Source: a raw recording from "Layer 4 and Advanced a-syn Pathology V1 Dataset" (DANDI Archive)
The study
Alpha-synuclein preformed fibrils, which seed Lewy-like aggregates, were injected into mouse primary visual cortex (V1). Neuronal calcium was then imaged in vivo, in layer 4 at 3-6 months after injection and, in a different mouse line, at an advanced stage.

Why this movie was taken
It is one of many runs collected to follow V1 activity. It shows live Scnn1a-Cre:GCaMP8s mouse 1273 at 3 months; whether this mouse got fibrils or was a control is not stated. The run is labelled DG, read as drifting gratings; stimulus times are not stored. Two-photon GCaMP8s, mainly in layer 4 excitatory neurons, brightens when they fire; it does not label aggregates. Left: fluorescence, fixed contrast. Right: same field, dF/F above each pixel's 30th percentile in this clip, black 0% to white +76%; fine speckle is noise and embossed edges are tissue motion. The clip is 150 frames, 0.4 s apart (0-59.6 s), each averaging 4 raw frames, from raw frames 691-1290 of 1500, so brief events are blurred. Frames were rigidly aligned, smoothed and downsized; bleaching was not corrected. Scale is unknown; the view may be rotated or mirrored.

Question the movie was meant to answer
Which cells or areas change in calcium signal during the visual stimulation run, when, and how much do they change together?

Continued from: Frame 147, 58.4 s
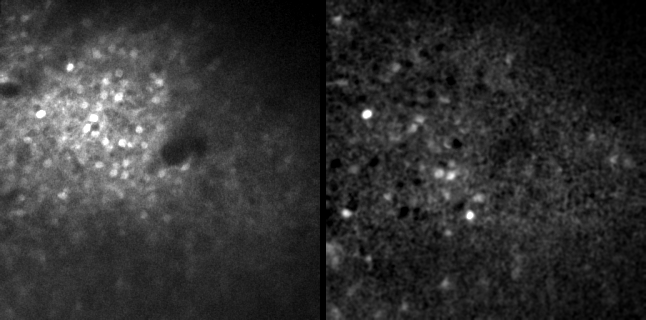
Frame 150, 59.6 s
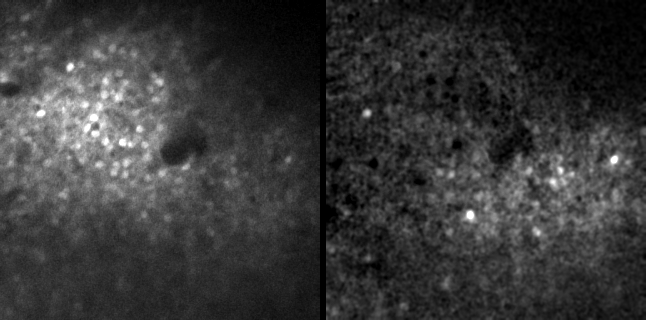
Layer 4 activity shifts to tissue below and beyond the large vessel, where one neuron probably fires a strong bout. This far soma is modestly raised at 58.4 s, reaches the top of the dF/F scale by 58.8–59.2 s and holds, in raw fluorescence too. A soma nearer the vessel flashes at 58.8 s and dims by 59.2 s, fitting a brief burst, while a small group between them brightens through 59.6 s. The lower soma stays high, but the far-side-vessel soma and the adjacent lower pair dim, as expected when firing slows.

Haze rises around the newcomers to nearly 40% above its usual level while the upper cluster stays at 5–10% and never falls below its own, and cell outlines hold. Tilt is therefore unlikely, and regional neuropil activation is the better reading, the same region having lit up at 12.0, 15.6 and 51.6 s. Whether a stimulus or arousal drives it is unknown. Across the clip, two patterns coexist: staggered firing by a few scattered cells at a time, and brief rises and lulls of the neuropil shared across the field or this region.

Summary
Layer 4 excitatory neurons receive thalamic and local input. Spiking admits calcium, which brightens GCaMP8s. Here activity moved through scattered somata. Several cells were active early (0–7.6 s), led by a core neuron facing the large vessel; then a different neuron at the vessel's lower margin held from 10.0 to 12.4 s and its neighbour rose at 13.2 s. New cells followed: an upper-cluster soma (16.0 s), a cluster-edge soma (21.2–23.6 s), the early core neuron again (26.4–31.2 s, resuming by 37.6 s), a lower-cluster neuron (36.0–40.4 s), an upper-cluster row (40.4–45.2 s) and several separated somata (46.4 s). Late activity included core and upper cells (52.4 s), far-side and lower cells (58.4 s), and cells beyond the vessel (59.6 s). Differing tuning or spontaneous firing could explain the turnover. Behind these cells the whole field rose and fell by up to about 16%. Quiet somata changed less than their brightness would predict for a change of light, and cell outlines stayed sharp, so most of these swings fit shared neuropil calcium rather than light level or focus.

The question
The movie answers this partly. Individual somata clearly change, in dF/F and raw fluorescence: the vessel-margin neuron at 12.0 s, the cluster-edge soma at 21.6 s, lower-flank and distant cells at 46.4 s, and lower and far cells at 59.6 s. Their timing is mostly staggered: among 44 of the most active somata, typically 5 and at most 9 were well above their surroundings at once, and after subtracting nearby background the median pairwise correlation was about zero (−0.07), with 9% of pairs above 0.5. The tissue between cells behaves differently. Its patches fluctuate together, with correlations from about 0.9 nearby to 0.7 across the field, as reported for layer 2/3 neuropil in mouse V1 (PMC5519560). One region below and beyond the large vessel also rises on its own at 12.0–16.4, 50.4–52.0 and 58.8–59.6 s. Without stimulus times, visual responses cannot be separated from spontaneous firing, nor any fibril effect judged.

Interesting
1. A partly shared set recurs: a core soma facing the large vessel, an upper-cluster soma and a lower cluster-edge soma are raised at 0–3 s and again around 37–46 s, and quiet at 12–20 s. This could be a repeated ensemble. The core and upper positions look dark at 58.4–59.6 s because they have fallen below a baseline set while they were often active; cell outlines match between the early and later periods, so focus drift is a weaker explanation. Confidence is moderate. Stimulus-aligned repeats with volumetric imaging and an inert structural label would test it.

2. Some neurons hold signal for seconds (10.0–12.4 s, 26.4–31.2 s). This could reflect sustained drive or repeated bursts; a half-decay near 0.2 s in mouse brain (PMC10060165) makes slow clearance of one burst unlikely, though display saturation hides rate changes. I am confident of the plateaus, not their cause. Faster imaging with cell-attached recording would separate these; known treatment groups are needed before invoking pathology.

3. The regional haze has nearly the same outline each time, brings several somata up with it, and ends within 0.4 s at 16.8 and 52.4 s. The vessel does not lose raw brightness and cells stay sharp, so local neuropil input or arousal is likelier than repeated tilt. Confidence in a neural origin is moderate, in its cause low. Stimulus timing, locomotion and pupil tracking with a calcium-insensitive reference channel would help.

